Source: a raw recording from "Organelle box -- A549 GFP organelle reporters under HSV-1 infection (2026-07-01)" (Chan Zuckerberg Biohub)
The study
Live A549 human lung adenocarcinoma cells, each well carrying one GFP-tagged organelle marker, are left uninfected or infected with mCherry-tagged herpes simplex virus 1 at MOI 3 and imaged on a spinning-disk confocal.

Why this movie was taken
It is one field of the uninfected control (well A2; 9 fields), for comparison with infected fields (well B2; 16 fields) carrying the same marker. Nobody chose it for what it shows. Top left: GFP-tagged H2BC21, marking chromatin, as a maximum projection that may not span the cells' whole depth. Top right: label-free phase, one plane. Bottom left: the virus's mCherry channel, one plane; no virus was added to this well. Bottom right: Hoechst (DNA), one plane. Seven frames, at 0, 3, 6, 9, 12, 15 and 18 h after virus was added to the infected wells; 0.351 µm per pixel. Cells can move, divide or detach unseen between frames. Fluorescence has fixed contrast and gamma 0.7, and the brightest parts can saturate. Bleaching, drift and focus are not corrected. Fields of one well may overlap and are not independent replicates.

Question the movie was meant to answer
How do chromatin, nuclei and cells look over 18 h without virus, and what, if anything, changes?

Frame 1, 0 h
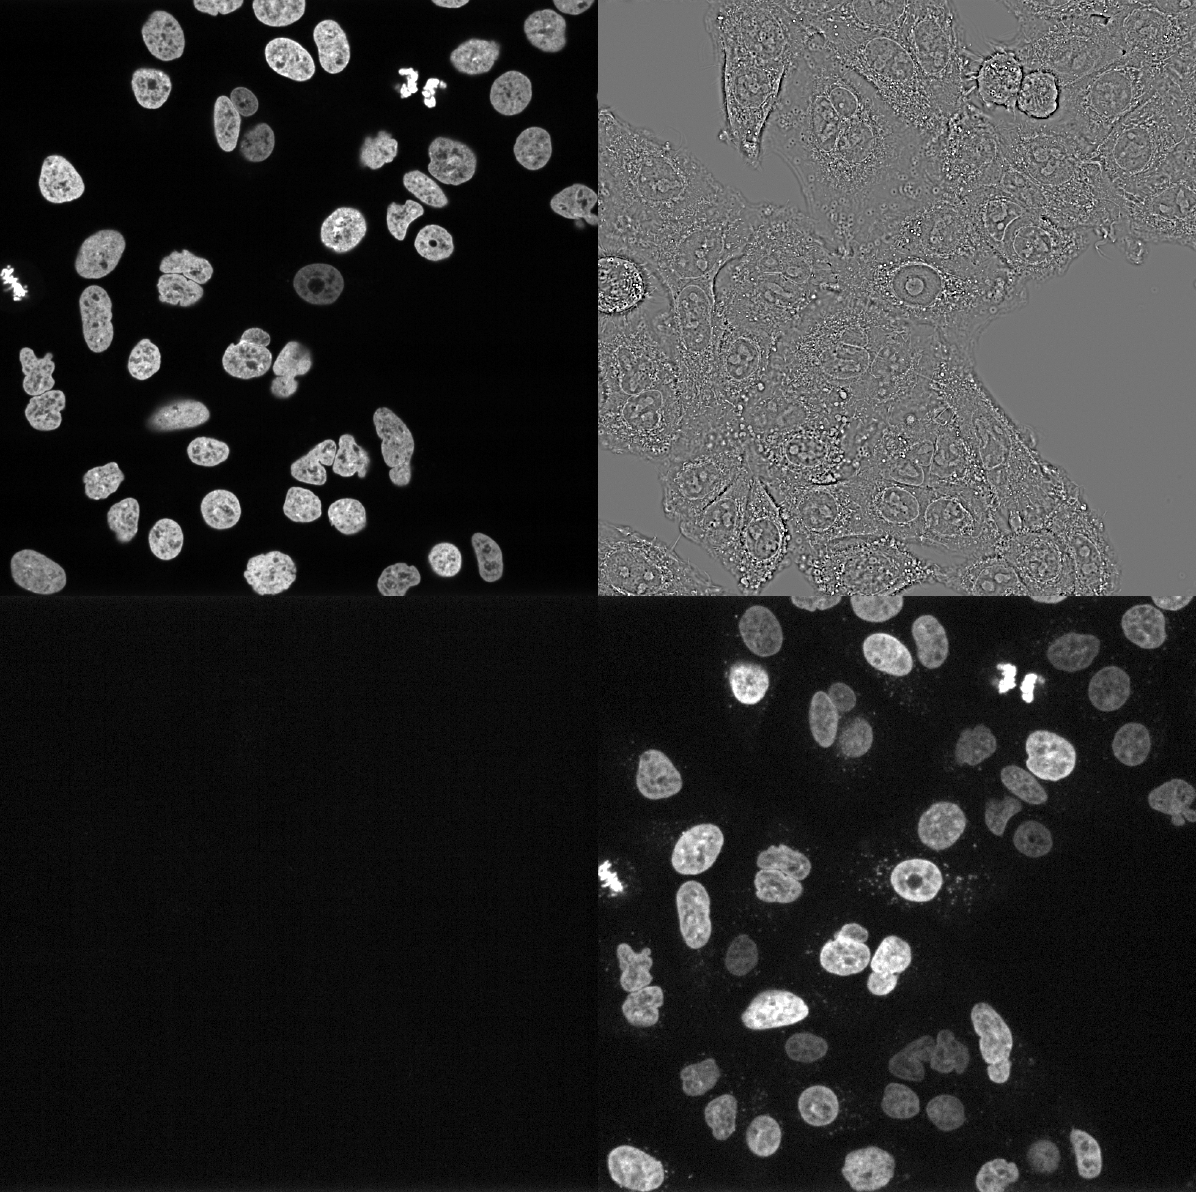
These A549 lung adenocarcinoma cells carry their DNA wound on nucleosomes, and GFP-tagged H2BC21, a histone H2B, makes that chromatin visible. Between divisions, chromatin fills the nucleus except for the nucleoli, where ribosomes are assembled. At mitosis it condenses into chromosomes, and the cell rounds up. HSV-1 replicates in nuclei and is known to push host chromatin toward the nuclear edge, so this uninfected well shows what growth, division and repeated imaging do alone.

The cells form a flat, cohesive sheet with free edges and open space to grow into. Most are in interphase, with textured chromatin around dark nucleolar gaps. The population is cycling: one pair of rounded, touching cells holds two separate condensed chromatin masses, fitting late mitosis, and a rounded cell at the field's edge has a compact chromosome mass, probably near metaphase. Several nuclei are lobed or closely paired, suggesting irregular or binucleate cells, as aneuploid cancer lines often have.

H2B and Hoechst do not scale together. One nucleus with a large central nucleolus is weak in H2B but strong in Hoechst, with Hoechst specks in its cytoplasm; reporter expression and dye uptake or efflux probably differ between cells. The mCherry channel shows no viral signal, as expected.

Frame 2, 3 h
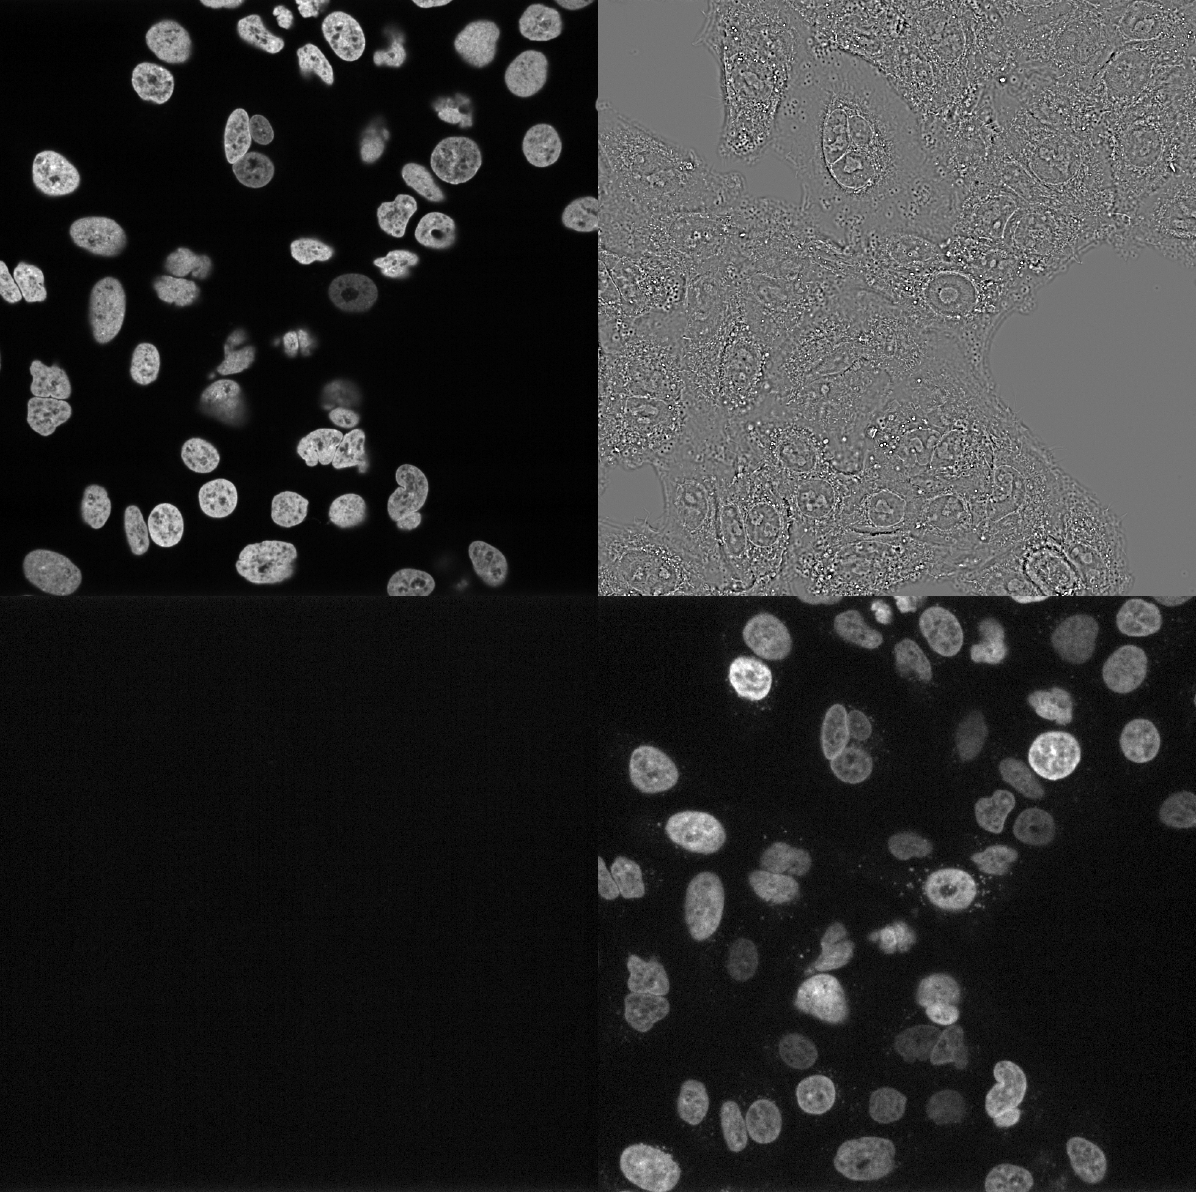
The uninfected sheet keeps cycling. The metaphase-like cell at the edge is replaced by two adjacent interphase nuclei, so it has very probably divided. The late-mitotic pair has also left mitosis: two small, lumpy nuclei about 30 µm apart, each with Hoechst content close to one of the former masses, are probably its daughters, their chromatin decondensing as nuclear envelopes re-form and the cells spread. Other mitoses probably ran wholly between frames. Two smaller nuclei flank the place of a large round one beside the weakly H2B-labelled cell. Near the upper edge, another pair replaces a large nucleus and together holds about as much H2B as it did, and two small, compact, still lumpy nuclei lie where a further large nucleus was.

Phase now shows three nuclei apparently sharing one broad, spread cell, strengthening the earlier suggestion of multinucleate cells. Several lobed nuclei have shifted and blurred, consistent with movement or changing height.

Near the lower free margin, a small bright nucleus gives way to two faint H2B patches about 10 µm apart within an oval, sharply outlined cell. They are probably separating chromosome sets lifted mostly out of the imaged depth by mitotic rounding; injury is not excluded. Elsewhere chromatin keeps its texture and nucleolar gaps, and mCherry remains absent.

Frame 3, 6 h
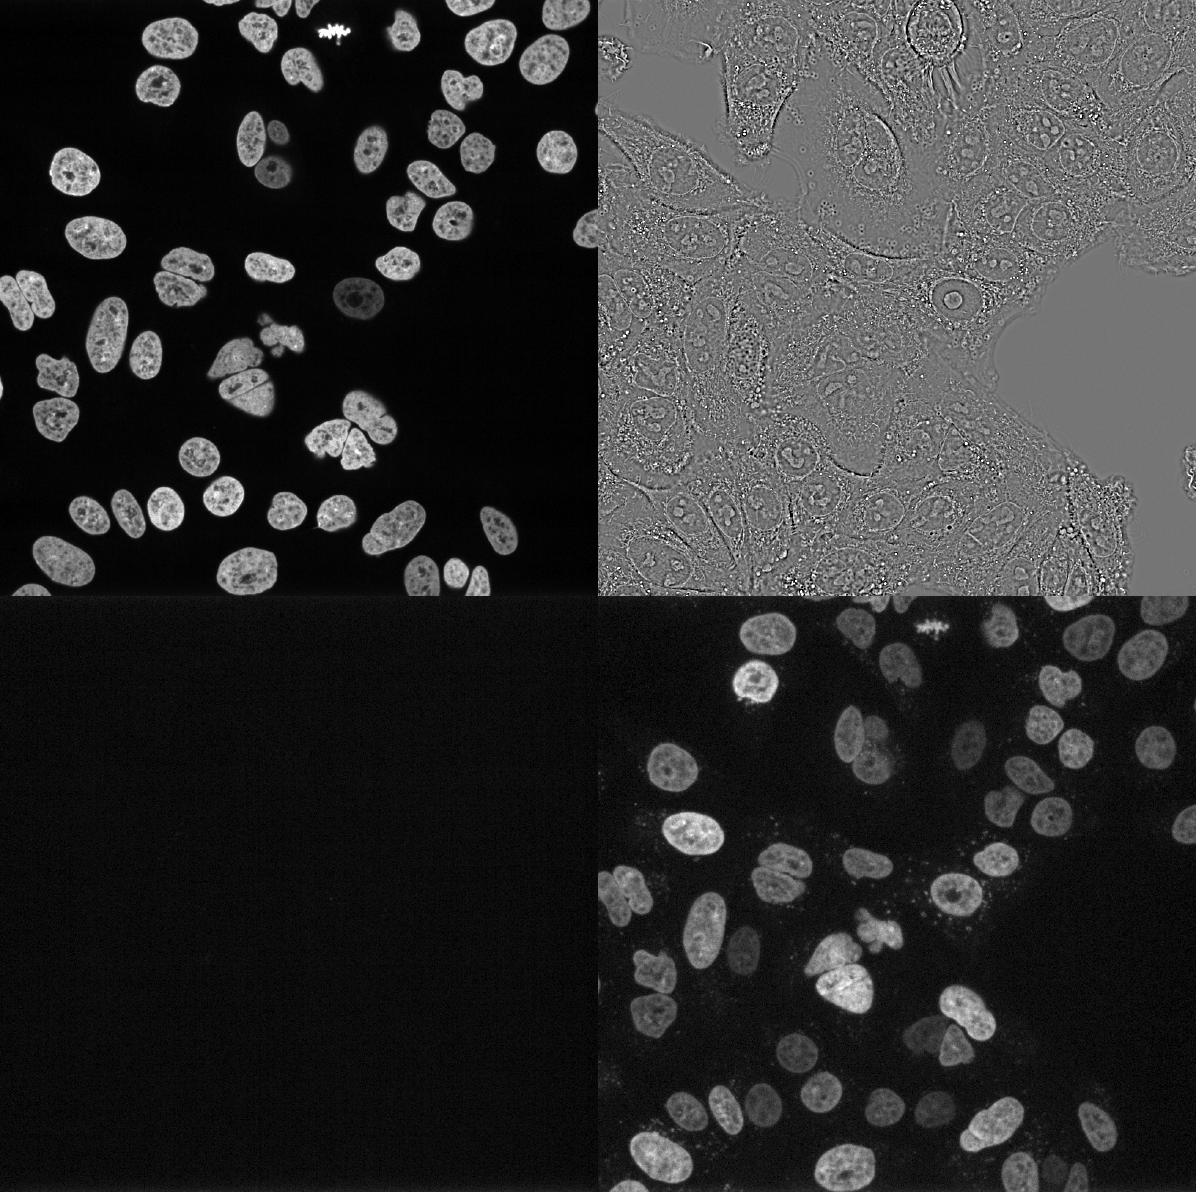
The uninfected sheet is still dividing. A large oval nucleus near the top has been replaced by a bright, ragged-edged chromosome plate seen side-on. Its cell has rounded up in phase and is tethered by retraction fibres, which fits metaphase. A large, round, Hoechst-bright nucleus in the upper right has been replaced by two smaller, dimmer ones with nucleolar gaps. A G2 cell probably divided unseen, sharing its replicated DNA between daughters.

At the lower margin, two small intact nuclei now lie where a sharply outlined cell had held faint H2B at 3 h. This favours mitotic rounding over the injury I considered, though a neighbour could have moved in.

The nuclei that looked blurred are sharp again, so the earlier blur was probably height or focus rather than chromatin change. One lobed nucleus has small chromatin bodies beside it, possibly micronuclei. The sheet has covered the small gap on its left side, and the virus channel remains blank.

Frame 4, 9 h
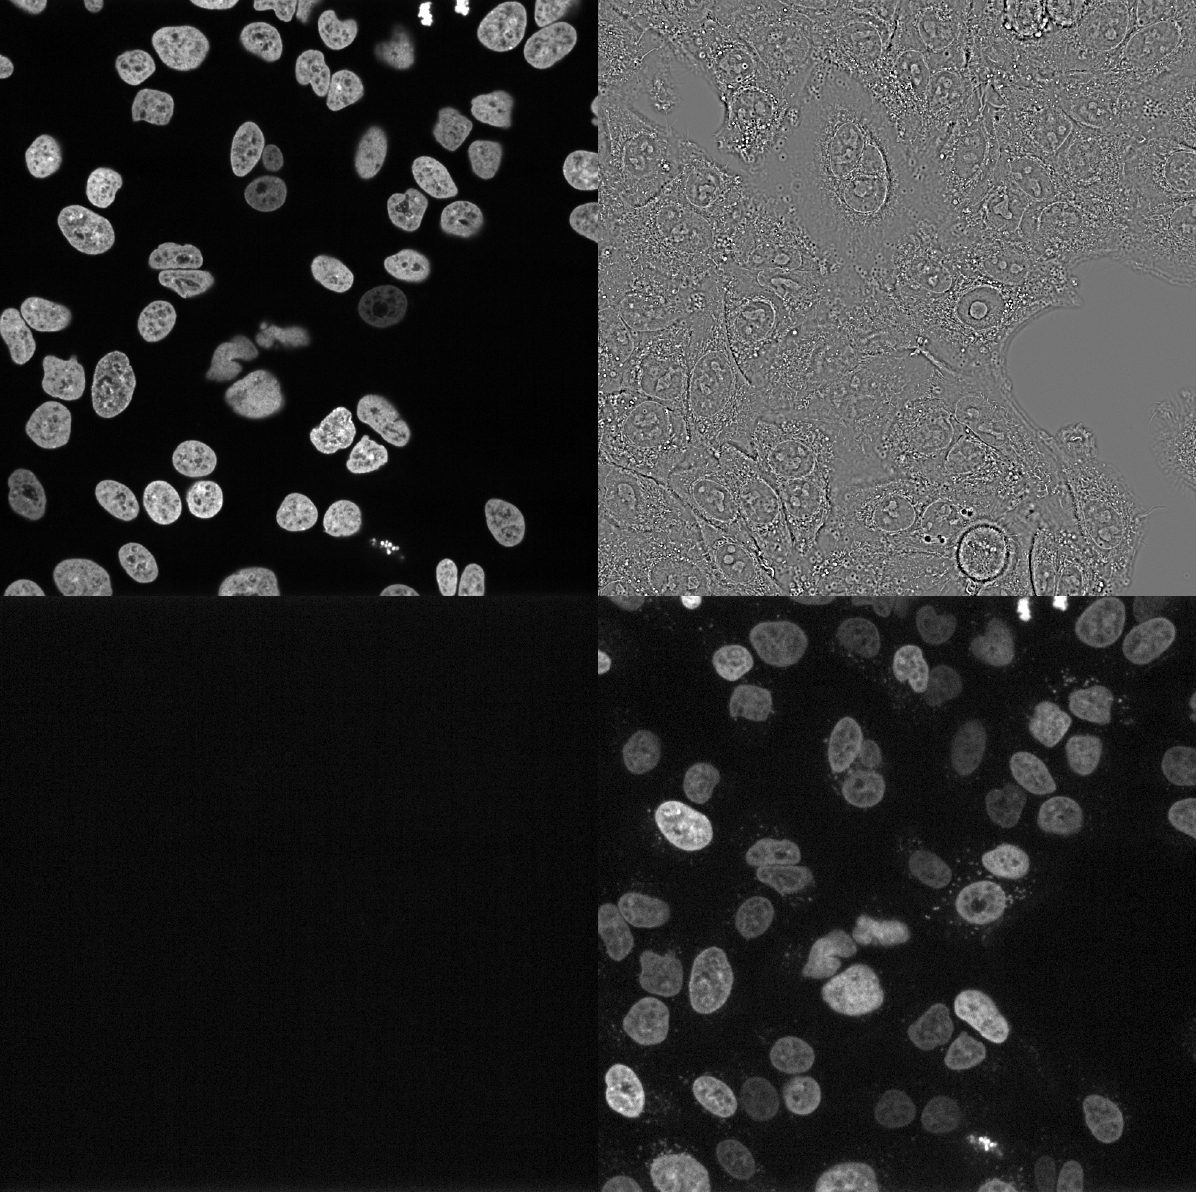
The uninfected sheet is still dividing. The side-on metaphase cell has left mitosis: its plate is gone, and interphase nuclei lie nearby, probably including its daughters. A different cell at the upper edge now holds two compact, separated chromosome masses, fitting anaphase or telophase. Two smaller, dimmer nuclei flank the former place of a large nucleus at upper left. The very Hoechst-bright nucleus nearby is likewise replaced by a pair, so both cells probably divided unseen.

Near the lower edge, a large, Hoechst-bright lobed nucleus has given way to clustered bright H2B clumps in a smooth, rounded cell. Prometaphase, with only part of the chromosome set captured, fits best; the intact outline argues against apoptosis, but does not exclude it.

The three nuclei in the broad cell remain together, supporting a lasting multinucleate state. A creased nucleus in the central cluster now looks smooth, through unfolding or a height change. The sheet is narrowing its open gaps, and mCherry stays blank.

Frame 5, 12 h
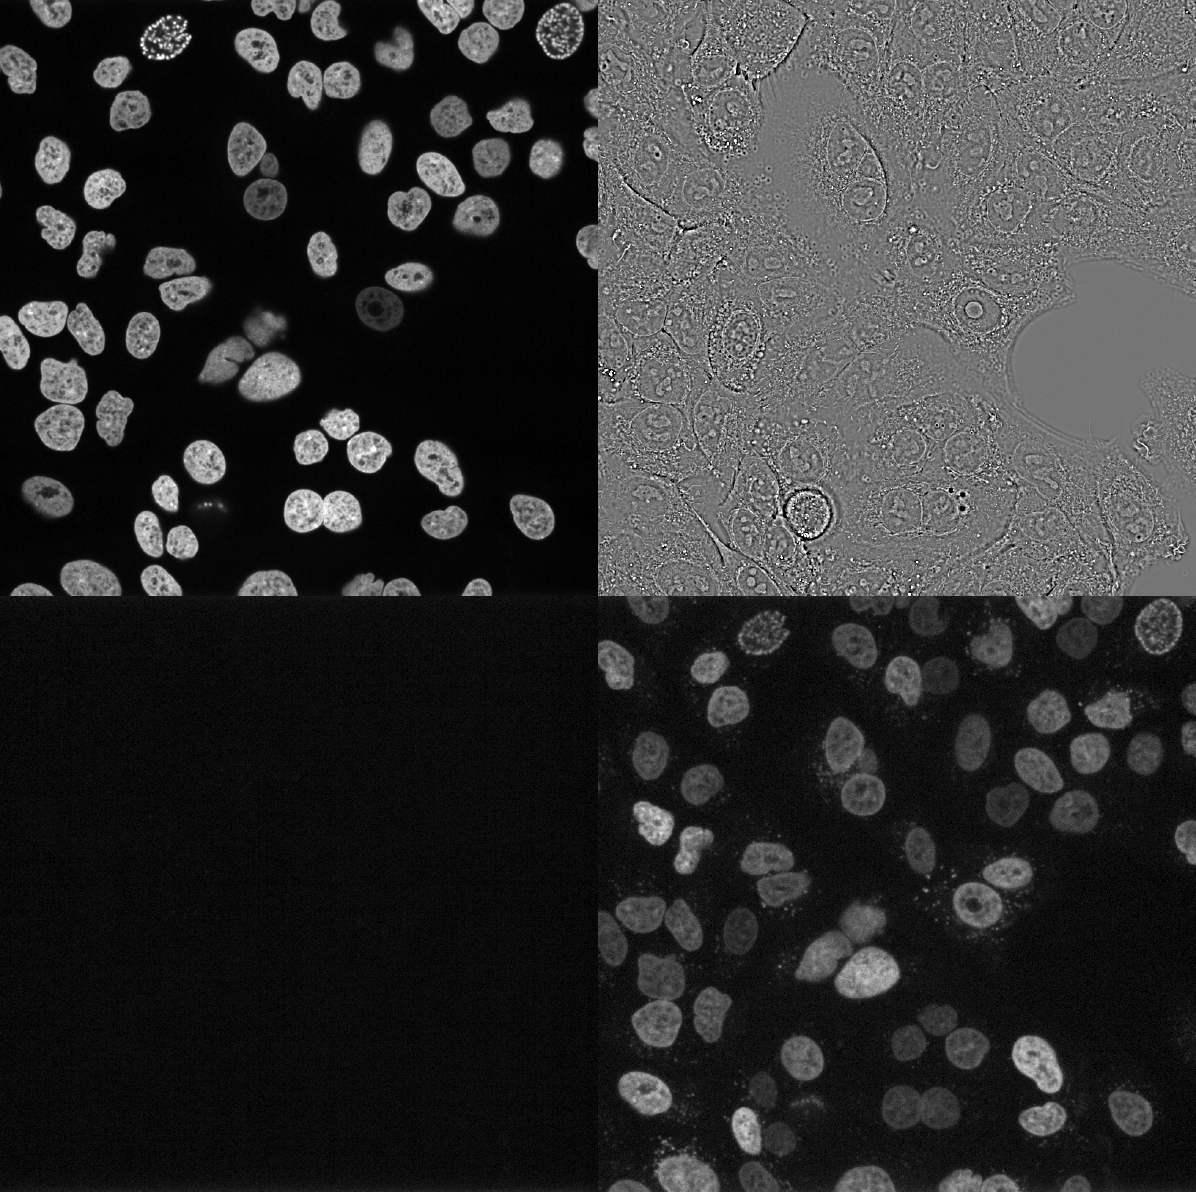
The uninfected sheet is dividing briskly, with several stages of mitosis visible at once. Two nuclei at the upper edge fit prophase: their chromatin has condensed into discrete clumps, seen with both H2B and Hoechst, inside outlines that still look nuclear. Such clumping therefore occurs without virus.

At lower left, a newly rounded cell holds only a faint row of H2B dots, probably chromosomes mostly outside the imaged depth. The clumped, rounded cell seen at 9 h is gone, with no debris and an interphase nucleus nearby. This favours mitosis over apoptosis, although the daughters cannot be assigned with certainty.

Other cells probably divided unseen. Two smaller, still Hoechst-bright nuclei replace the brightest nucleus at left, and two lobed nuclei flank the place of a large, coarse-textured one. Of two adjacent coarse-textured nuclei, one appears to have become two small ones.

The three-nucleus cell persists, cells cover more open space, and mCherry remains blank.

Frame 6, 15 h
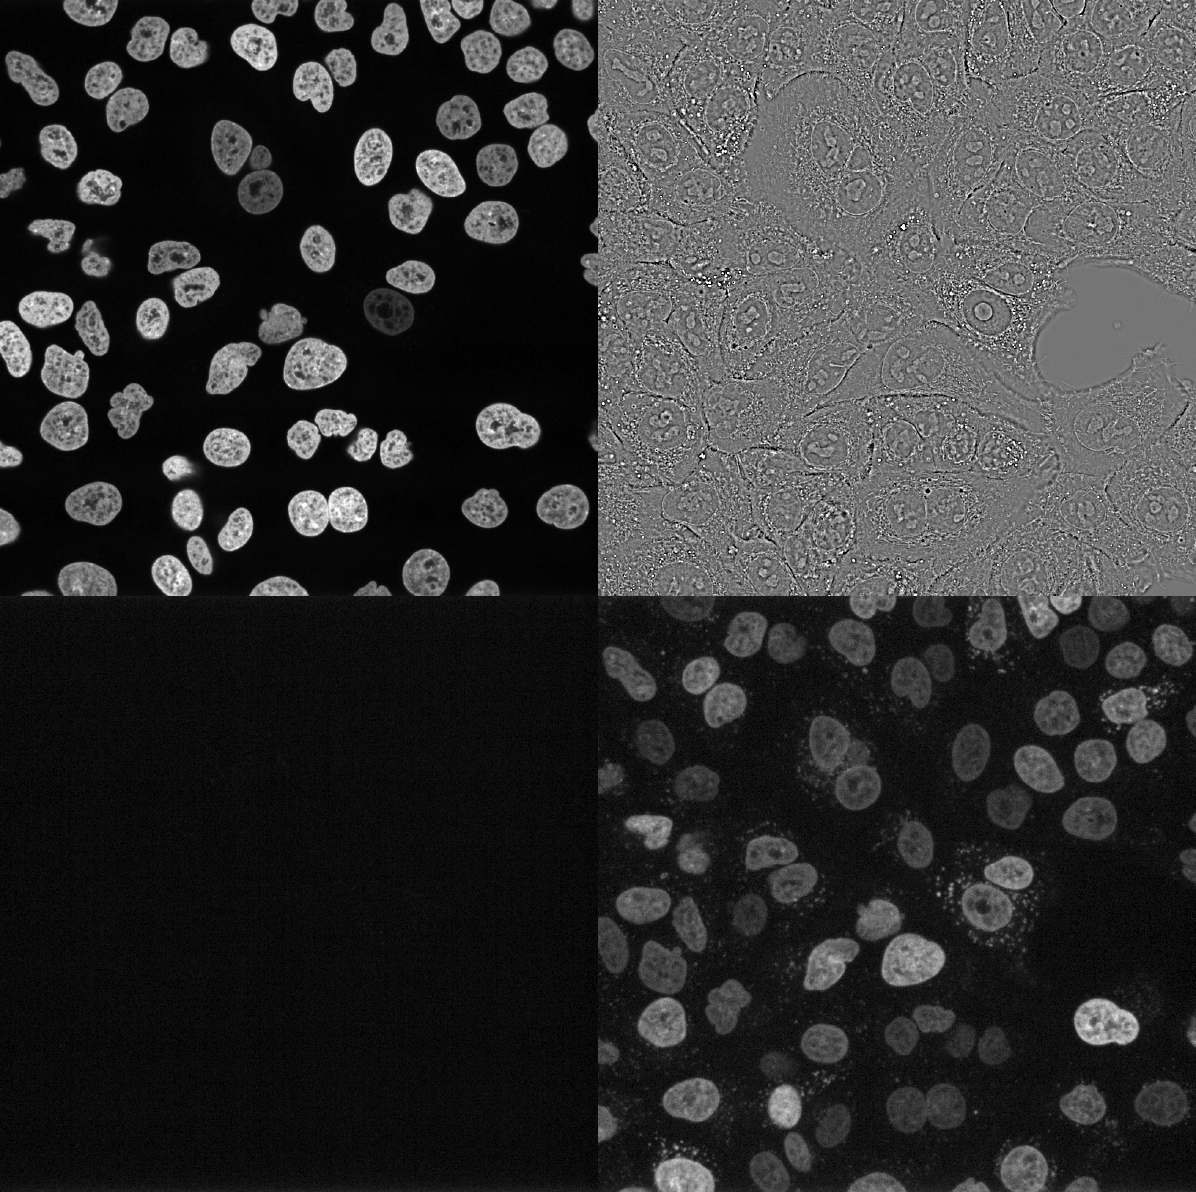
The mitoses seen at 12 h have apparently finished, and no nucleus now shows clearly condensed chromosomes. Both clumped nuclei at the upper edge are gone. Two smooth-outlined nuclei with nucleolar gaps, a likely daughter pair, lie where each was, which supports prophase. The rounded cell at lower left has flattened and one more interphase nucleus lies nearby, though sister pairs cannot be assigned. In the lower-central cluster, a round nucleus with bright chromatin is replaced by two small, ragged ones, probably daughters rebuilding their nuclei after an unseen division.

Space is being filled by movement too. The Hoechst-bright lobed nucleus appears to have travelled almost 30 µm toward the remaining gap, and the open area there has roughly halved. The three-nucleus cell simply keeps the broad lamella it already held, with neighbours pressing around it.

The blurred central nuclei are sharp again, again favouring height or focus over chromatin change. One lobed nucleus at left now appears as blurred pieces; tilt or early damage could explain it. mCherry remains blank.

